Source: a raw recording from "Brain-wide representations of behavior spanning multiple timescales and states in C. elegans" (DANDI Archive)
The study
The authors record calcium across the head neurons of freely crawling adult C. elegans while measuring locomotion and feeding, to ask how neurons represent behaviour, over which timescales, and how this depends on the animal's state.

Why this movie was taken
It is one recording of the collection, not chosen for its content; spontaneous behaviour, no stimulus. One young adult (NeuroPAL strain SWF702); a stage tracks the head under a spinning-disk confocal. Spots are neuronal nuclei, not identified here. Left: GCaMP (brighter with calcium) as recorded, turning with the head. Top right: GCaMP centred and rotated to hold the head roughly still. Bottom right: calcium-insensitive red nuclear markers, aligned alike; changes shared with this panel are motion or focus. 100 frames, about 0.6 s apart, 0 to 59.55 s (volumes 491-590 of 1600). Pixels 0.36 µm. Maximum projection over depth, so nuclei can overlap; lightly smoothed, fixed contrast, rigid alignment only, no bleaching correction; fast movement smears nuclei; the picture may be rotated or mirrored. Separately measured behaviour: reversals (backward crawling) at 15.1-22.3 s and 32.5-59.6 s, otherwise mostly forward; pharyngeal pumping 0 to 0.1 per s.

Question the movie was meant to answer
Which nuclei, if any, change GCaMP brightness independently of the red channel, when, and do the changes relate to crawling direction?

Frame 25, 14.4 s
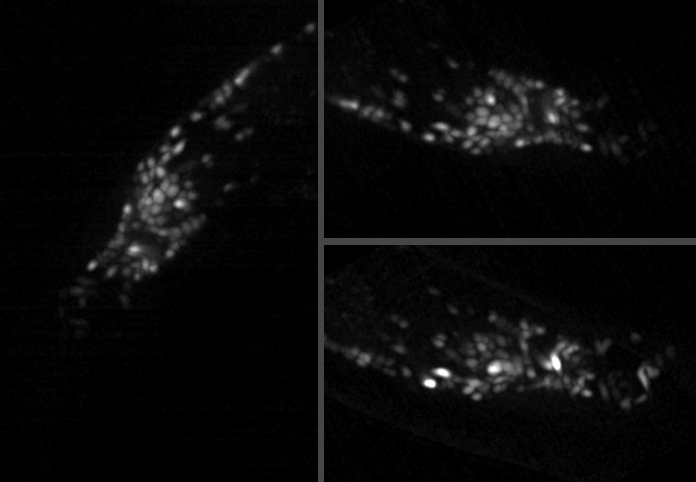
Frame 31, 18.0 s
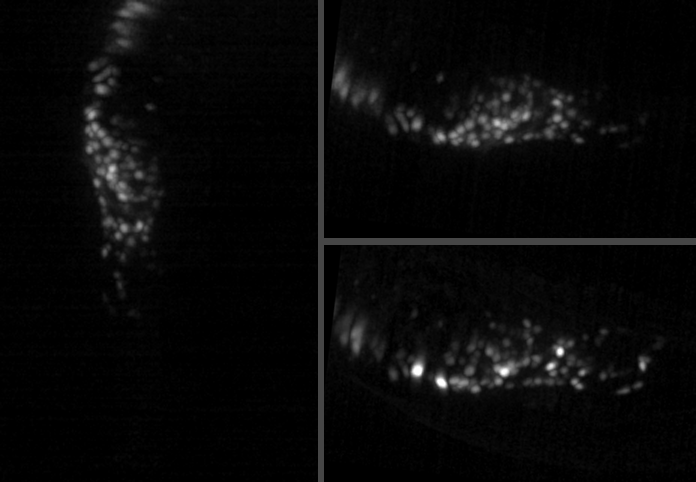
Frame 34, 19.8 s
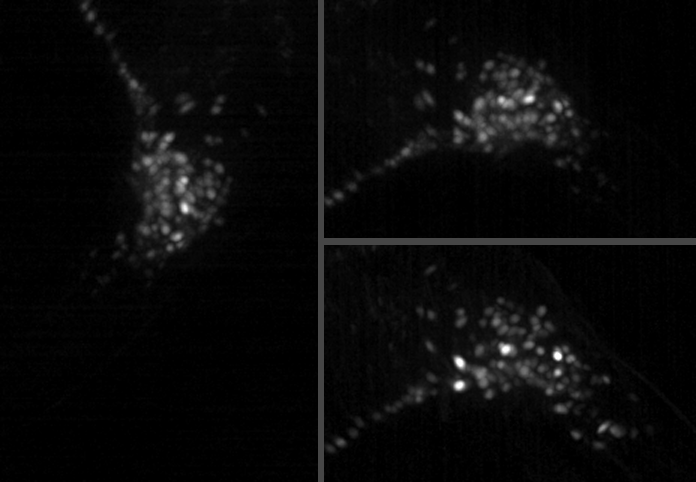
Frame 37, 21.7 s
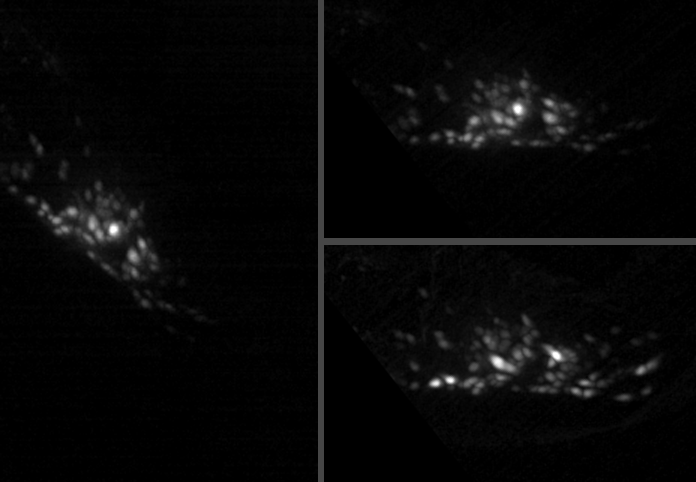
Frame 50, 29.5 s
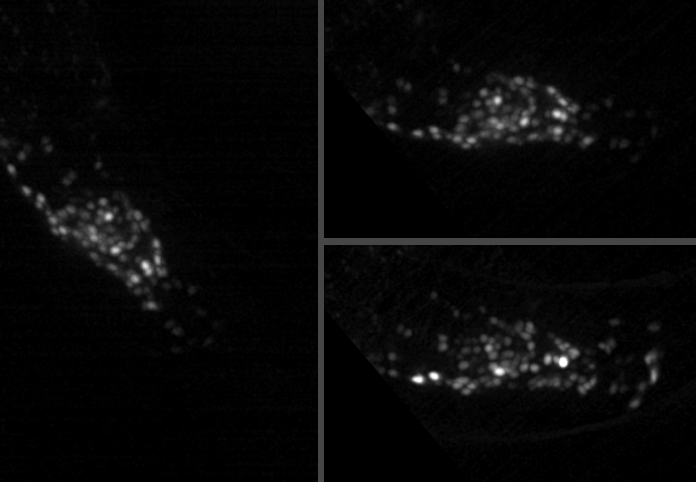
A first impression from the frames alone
Forward candidate falls before the first reversal but only after the second begins. Seen: its GCaMP weakens from about 11-12 s while the worm is still crawling forward but slowing, reaches a quarter or less by 17.4 s, recovers to near its opening level at 31.9 s, then falls only after the second reversal starts at 32.5 s. Faint red at its place changes much less, and the recovery excludes bleaching. Inference: a pure direction signal should not lead one switch and lag the other. The cell may follow forward speed or drive, so that the first reversal came after drive ran down while the second interrupted it. Roll around 17-18 s makes the lowest values less certain.

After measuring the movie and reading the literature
Forward-crawling neuron dims as the worm slows
One worm nerve cell that glows during forward crawling dimmed while the worm was slowing and went dark in reverse; its early fall before one of two reversals fits slowing, and does not show that the cell predicts the reversal.

Limits first: this is one unidentified nucleus with two reversals, velocity is known only as 3 s means, and one of the two comparison animals went against the reading I favour.

A nucleus in the upper rear part of the head cluster is very bright while the worm crawls forward and nearly disappears when it backs up. The first reader saw it dim before the first reversal but only after the second began, and proposed a drive that ran down once and was interrupted once.

The timing is largely there. I tracked the nucleus by local red registration in linearised intensities. The display clips it until about 11 s, so its opening level, about 920 units, comes from its rim. It drops to a shelf at 0.71 of that from 11.4 to 13.8 s, is at 504 when the reversal starts at 15.1 s, and reaches 165 at 17.4 s. It recovers to 699 at 31.9 s, three quarters of the opening level, then falls from the second onset. Neighbouring nuclei change far less. About half of the first fall precedes reversal. The red-divided ratio, however, drops clearly only at 15.0 s, though red partly follows green.

The contrast is smaller than it looks. The steep decays start about 0.9 s before and 0.3 s after onset, one or two volumes, and the 14.4 s volume has a red dip. The shelf fits slowing: speed fell from 0.10 to 0.06 mm/s, and smoothed forward speed explains 93-94% of the trace against 84% for direction. Before both reversals speed was about 0.06 mm/s and the cell sat at 0.71 and 0.76 of plateau, so different drive levels are not needed.

In other animals an early decline occurs at 3 of 9 pooled reversal starts, all after slowing. One, in rec_16049377, comes before a reversal that followed a heat pulse; such a decline is unlikely to have caused it. But slowing without decline also occurs, rec_16049377 levels do not map onto speed alone, and in rec_16049385 direction beats speed (0.76 against 0.57). Speed coding is therefore supported in this clip and not established across animals.

The depth projection could mix in overlapping nuclei, most at 17-24 s; display clipping hid the true opening level and made the recovery look complete; the excerpt holds only two reversals. None readily produces the 5-8-fold excursion.

Forward- and speed-related signals are known for RID (PMC5120884), AIY (PMC8139836) and in whole-brain data (PMC8439659). The source paper was not opened. Seen: the trace and its fit to coarse speed. Untested: cause, identity and any predictive lead.

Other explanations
1. Run-down of forward drive triggers the first reversal, the second is an interruption (about 10%). For: half of the first fall precedes onset; steep phase about 0.9 s early. Against: similar activity and speed before both reversals; a similar decline precedes a reversal following a heat pulse (1 event). Not excluded.

2. Direction signal with slow decay, plus motion, focus or head-bend noise (about 25%). For: direction fits best in rec_16049385; no early decline at 6 of 9 starts; single-frame dips at 4.2 and 9.0 s; red 0.63 at 14.4 s. Against: the shelf spans five volumes with red at 0.86; direction fits worse in the main clip and needs a 0.6 s lead.

3. Overlap or roll in the depth projection (about 5% for the main effect; larger for 17-24 s).

4. Bleaching: excluded as the whole cause by the recovery to 699; it could lower late levels.

5. Other behaviour or state not measured here (about 5%).

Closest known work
Nearest opened: PMC5120884 (RID): low in reversals, rising in forward movement; rate of calcium change correlates with acceleration and deceleration at transitions. Same: forward-active cell, change scales with velocity change. Differs: fall described after the forward-to-reversal transition, peak lags by about 10 s, cell identified.

PMC8439659 (opened): many neurons in moving worms tuned to velocity or curvature, with varied tuning; differs: no within-animal comparison of reversal starts in the passages read.

PMC8139836 (opened): AIY calcium correlates with velocity as a corollary discharge.

PMC13277833 (opened): calls RIB forward-promoting, citing Li et al. 2014 (not opened).

PMC7014571 (opened): says crawling speed can be decoded from traces.

PMC8570696: abstract only.

Left as new: only a 0.9 s lead at one reversal in an unidentified cell.

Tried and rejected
- G/R ratio: noisy, and red partly follows green (slope 0.125), so it under-corrects. Taken at face value it stays at 3.2-4.6 until 14.4 s and drops to 3.1 only at 15.0 s, which weakens the early fall.
- Single broken-stick from 0 s: start 10.5 s, negative floor, sd 77; step plus decay sd 65 with more parameters.
- Frames 32, 40, 84 and 85 dropped from the model fit.
- In rec_16049377, 1 of 7 test frames mis-registered (frame 28); many frames in both comparison movies dropped out.
- Automatic half-fall times and 'fraction by onset' in the other movies are unreliable when the cell was still recovering; the 53.5 s event gave a meaningless fraction.
- Two guessed PMC ids were unrelated papers.

